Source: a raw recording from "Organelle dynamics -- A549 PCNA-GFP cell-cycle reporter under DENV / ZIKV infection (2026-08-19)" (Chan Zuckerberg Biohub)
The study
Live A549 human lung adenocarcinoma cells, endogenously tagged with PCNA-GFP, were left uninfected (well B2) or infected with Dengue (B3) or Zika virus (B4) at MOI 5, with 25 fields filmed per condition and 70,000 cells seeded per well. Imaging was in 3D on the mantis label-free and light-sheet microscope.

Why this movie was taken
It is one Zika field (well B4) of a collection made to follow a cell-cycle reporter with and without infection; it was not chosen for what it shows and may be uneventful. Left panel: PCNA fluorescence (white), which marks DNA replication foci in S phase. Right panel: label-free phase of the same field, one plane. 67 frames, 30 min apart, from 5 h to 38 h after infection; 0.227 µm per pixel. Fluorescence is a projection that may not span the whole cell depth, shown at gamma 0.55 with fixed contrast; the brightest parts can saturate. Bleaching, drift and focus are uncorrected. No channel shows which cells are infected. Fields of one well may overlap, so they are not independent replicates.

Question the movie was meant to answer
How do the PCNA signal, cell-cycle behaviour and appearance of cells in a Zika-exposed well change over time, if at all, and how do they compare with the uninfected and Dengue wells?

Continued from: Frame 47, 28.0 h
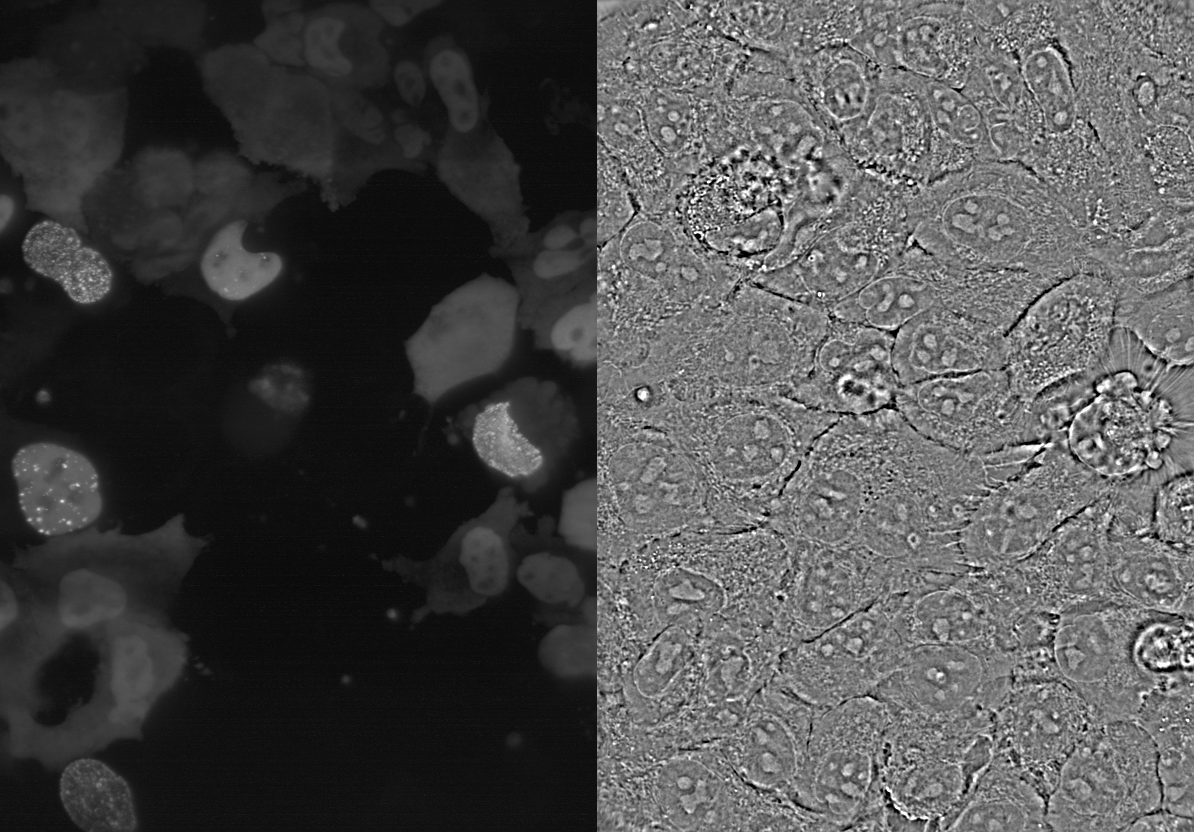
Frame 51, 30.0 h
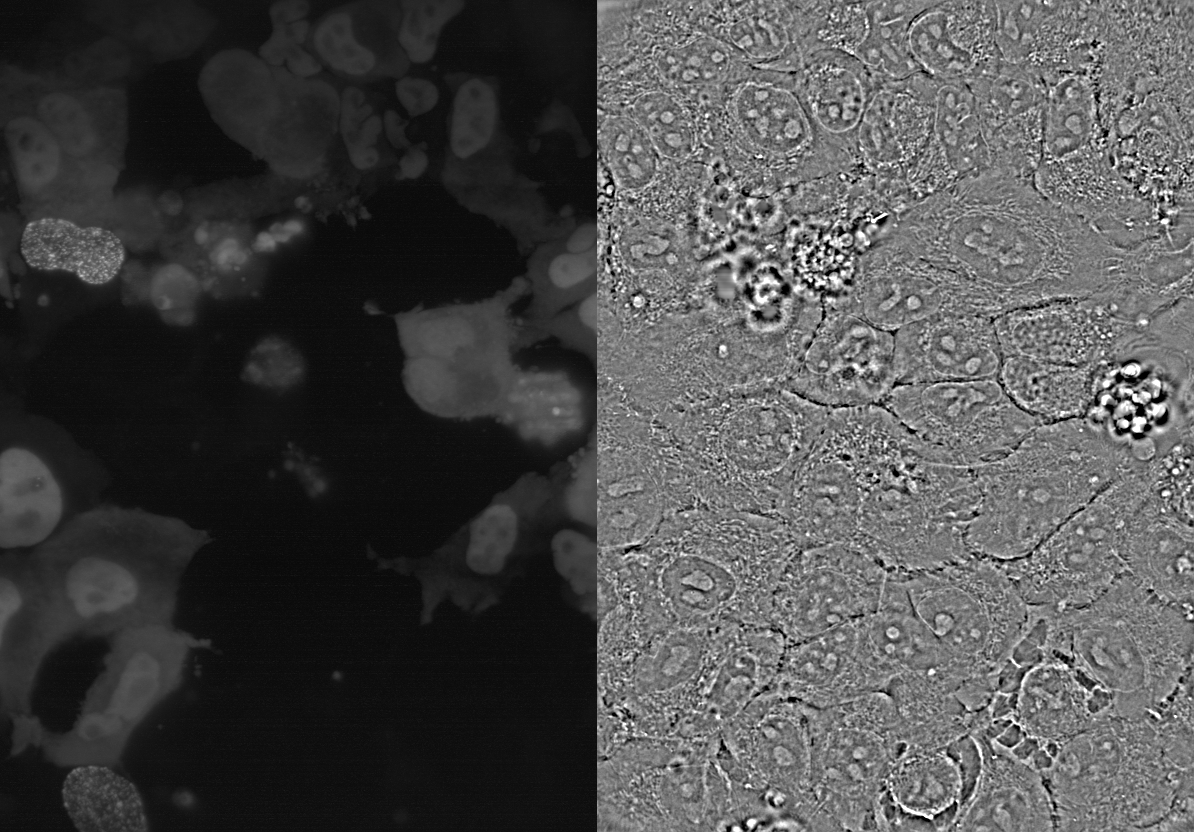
Division and death continue side by side. The cell right of centre, caught entering mitosis at 28 h, is a sphere by 28.5 h and has cleaved by 29 h with blebbing surfaces. Its daughters are flattening by 29.5 h, and at 30 h their nuclei are only just distinguishable from a cytoplasm still full of PCNA, so the envelopes have probably re-formed but little has been concentrated inside.

Its neighbour below confirms apoptosis: the foci-bearing crescent collapses into smooth clumps by 28.5 h, then PCNA-rich globules in a blebbed body. The notched upper-left nucleus loses almost all replication specks by 29 h, then breaks into smooth bodies by 29.5 h with no mitosis seen, so this cell probably died at the S–G2 boundary or in early G2. The granule-filled cell beside it disintegrates too, favouring death over engulfed debris. Adjacent deaths could reflect local spread of infection or shared stress, but neither is shown.

The left-edge cell finishes S phase by about 28.5–29 h and remains in G2. Around two reporter-negative cells near the lower right, dark crescent and polygonal spaces bridged by thin strands widen from 28 h, probably as the cells draw away from their neighbours, though large vacuoles are possible.

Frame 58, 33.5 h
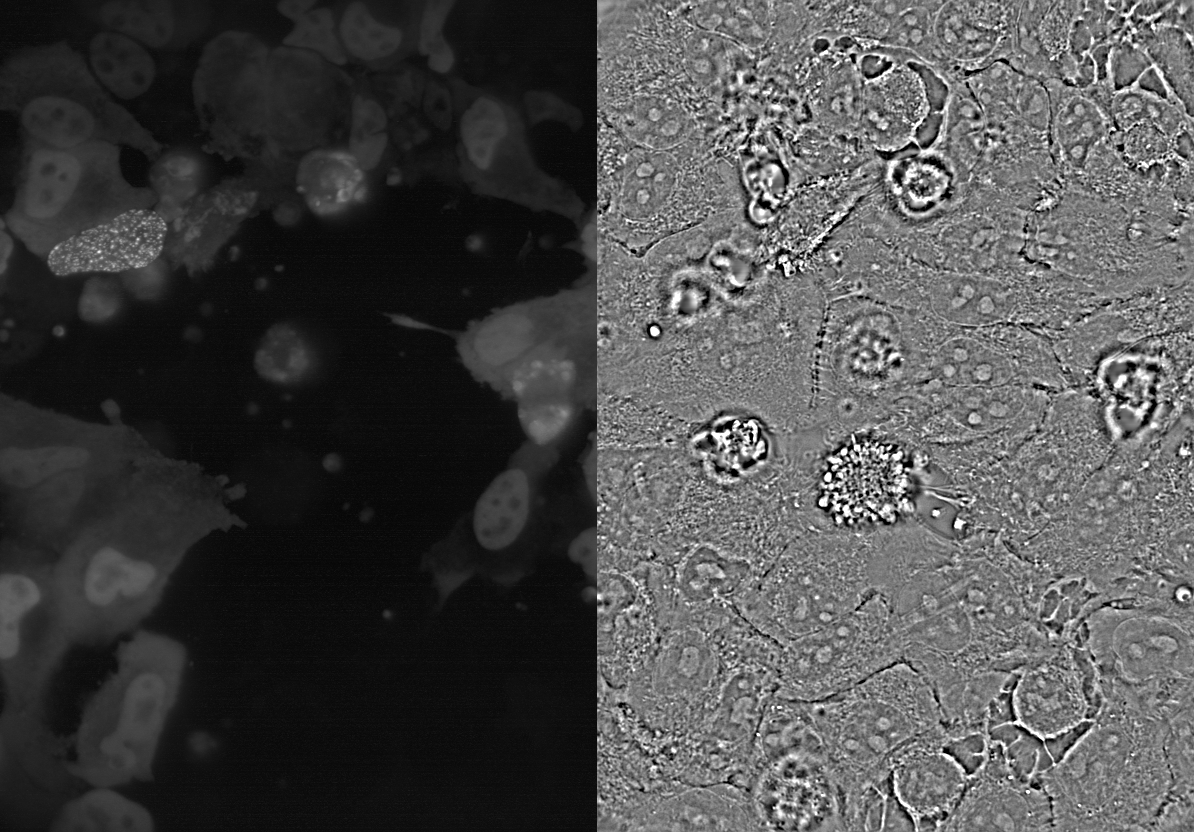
Death and division continue together, and death now reaches cells whose cycle the reporter cannot follow. Two cells with little or no PCNA-GFP contract from the flat central sheet: one is granular by 31 h and compact by 32 h, and the other blebs violently at 32.5 h, held by retraction fibres at 33.5 h. No daughters follow, so apoptosis is likely. Zika cytopathic effect is increasingly plausible, but needs the uninfected well for comparison.

Two other cells divide. The left-edge cell, in G2 since about 29 h, is a PCNA-filled sphere on retraction fibres at 31.5 h, blebs as it spreads at 32 h, and has two nuclei in broad cytoplasm by 33.5 h, a G2 of about 2–3 h. Above the centre, a reporter-negative cell aligns its chromosomes at 32 h while still fairly flat, and two nuclei follow by 33–33.5 h.

Replication also continues: the bottom-edge nucleus gathers fine foci into larger clusters by 32.5 h and turns almost diffuse by 33 h, fitting S-phase completion, while the upper-left nucleus stays in S phase with coarser, brighter foci. Crescent or polygonal spaces persist around two lower-right cells and open around upper ones from about 31.5 h. Junctional retraction is likely, though cell-in-cell engulfment or vacuoles are possible.

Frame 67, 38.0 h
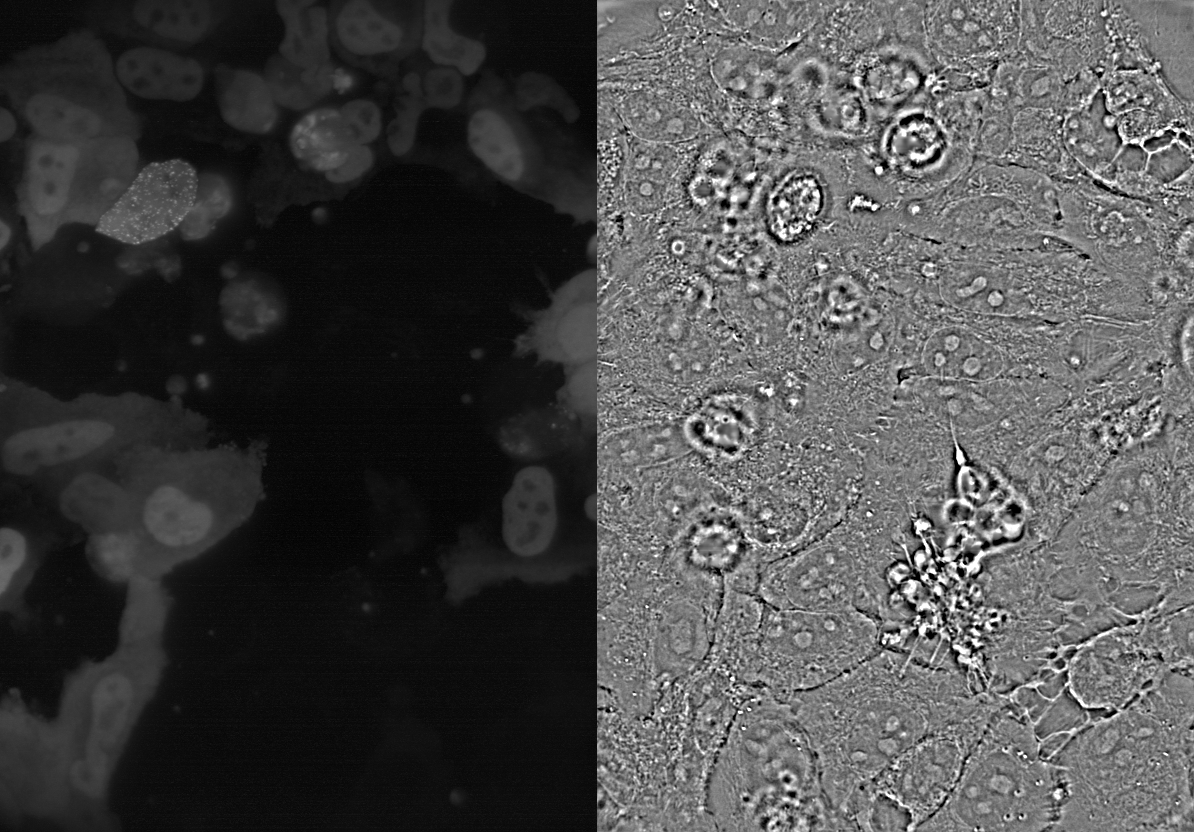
Cell death keeps spreading through this Zika-exposed sheet, and only one clearly replicating nucleus remains among the labelled cells. The large dim upper cell, bordered by crescent spaces at 33.5 h, holds together until 36 h, breaks into blebs by 36.5 h and leaves rounded remnants by 38 h. A left-edge cell blebs similarly by 35.5 h, and near the field centre another reporter-poor cell has collapsed into blebs at 38 h. None shows daughters, so apoptosis is likely. The right-hand apoptotic body gives way to a dim ghost with a few PCNA specks from 34.5 h, probably as its membrane becomes leaky (secondary necrosis).

Division has not stopped: above and left of the field centre, a reporter-negative cell stands on retraction fibres at 35 h with a bar of chromosomes across it, a metaphase plate, and has re-spread by 35.5–36 h, though its daughters are not clearly resolved.

The daughters born at 29 h still hold nearly as much PCNA in the cytoplasm as in the nucleus, about 6–9 h after cleavage. In the surviving S-phase nucleus, foci become finer and weaker over a more diffuse background by 38 h, without the large late clusters seen earlier. It may be slowing or nearing completion. Crowding, cell loss or infection could each reduce S-phase entry.

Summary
PCNA-GFP is diffuse in G1 and G2, gathers at forks in S phase, and spreads through the cell when the nuclear envelope opens at mitosis. At 5 h only two labelled nuclei were clearly replicating. Many switched to foci between 5.5 and 14.5 h, so the population was partly synchronous, and about 17–18 were replicating from 11.5 to 15 h. Foci generally became finer, then merged into large late-S clusters that vanished within about an hour as the last forks finished. A wave of mitoses followed, mainly from 14.5 to 29 h, often after only 0.5–3.5 h of G2. One bright nucleus instead stayed in G1 for at least 15.5 h, entered S phase at 21 h and died in it. Cells with little reporter divided throughout, for example at 10.5, 12, 14.5, 17.5, 19, 21.5, 23.5, 32 and 35 h.

The first probable death came at about 14 h. Several cells then collapsed from S phase, with condensed nuclei, blebs and no daughters, as in apoptosis. After 30 h deaths accumulated while a few cells still divided. By 38 h one labelled nucleus was clearly replicating, most others had diffuse PCNA, often with strong cytoplasmic signal, and rounded remnants lay across a still largely attached sheet.

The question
The PCNA signal, cell cycle and appearance all change. Replicating nuclei rise from 2 at 5 h to about 18 at 15 h, then fall to about 8 at 26 h and one at 38 h. Rapid S–G2–mitosis passage argues against a general G2 or mitotic block up to about 29 h, and divisions at 31.5–35 h show that mitosis was still possible later.

Other fields help. In three uninfected fields the area of phase image that looked blebbed or dying stayed at or below 0.4% at all sampled times; here it rose from about 0.2–0.6% to almost 4–5% after 33 h, and a second Zika field and a Dengue field each reached about 3%. The uninfected fields kept 3–11 replicating nuclei throughout. The second Zika field also kept many to the end, so the late loss of S phase seen here is not a property of the whole Zika well and may partly reflect the synchronous wave. Late in both Zika fields, diffuse nuclei held only about 2–2.7 times as much PCNA as the surrounding cytoplasm, against about 4–7 times in uninfected fields and 5–9 times in the Dengue field. Late death and weak nuclear PCNA are thus associated with the Zika well, death also with Dengue. There is one well per condition, cell density differs, fields of a well are not independent and infection is unmarked, so cause is not shown.

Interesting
1. Many daughters concentrate PCNA poorly in their nuclei. The pair born at 22.5 h reached about 2.5-fold enrichment within 4 h. The lower-left pair born at 15 h needed 4–6 h to show any clear enrichment, one cell staying near 1.5-fold until about 28 h, and the pair born at 29 h was still below about 1.6-fold at 36.5 h. The loss of enrichment in both Zika fields, but not in the uninfected or Dengue ones, makes it worth pursuing. Zika's NS2B3 protease degrades nuclear pore proteins in Huh7 cells (PMC7354628), but low PCNA in early G1 or slow import could also explain it. I am fairly sure of the difference, not of the cause. Test with an import reporter, nucleoporin staining and viral antigen in tracked daughters.

2. Several cells died with replication foci present, some beside each other (15.5–16.5, 21.5–22 and 28–28.5 h). S phase may sensitise cells to stress or infection, though many cells were then in S. I am moderately sure of the timing, but clustering may be chance. In other work, wild-type A549 cells resisted low-dose Zika and died readily only without RIG-I (PMC7349056), so dose or strain may matter here. Test with a caspase reporter, γH2AX, viral antigen and spatial statistics across wells.

3. Gaps bridged by threads open around some cells from 28 h and probably reflect junctional retraction; vacuoles or cell engulfment are possible. Confidence is low. Test with E-cadherin and membrane labels in 3D.

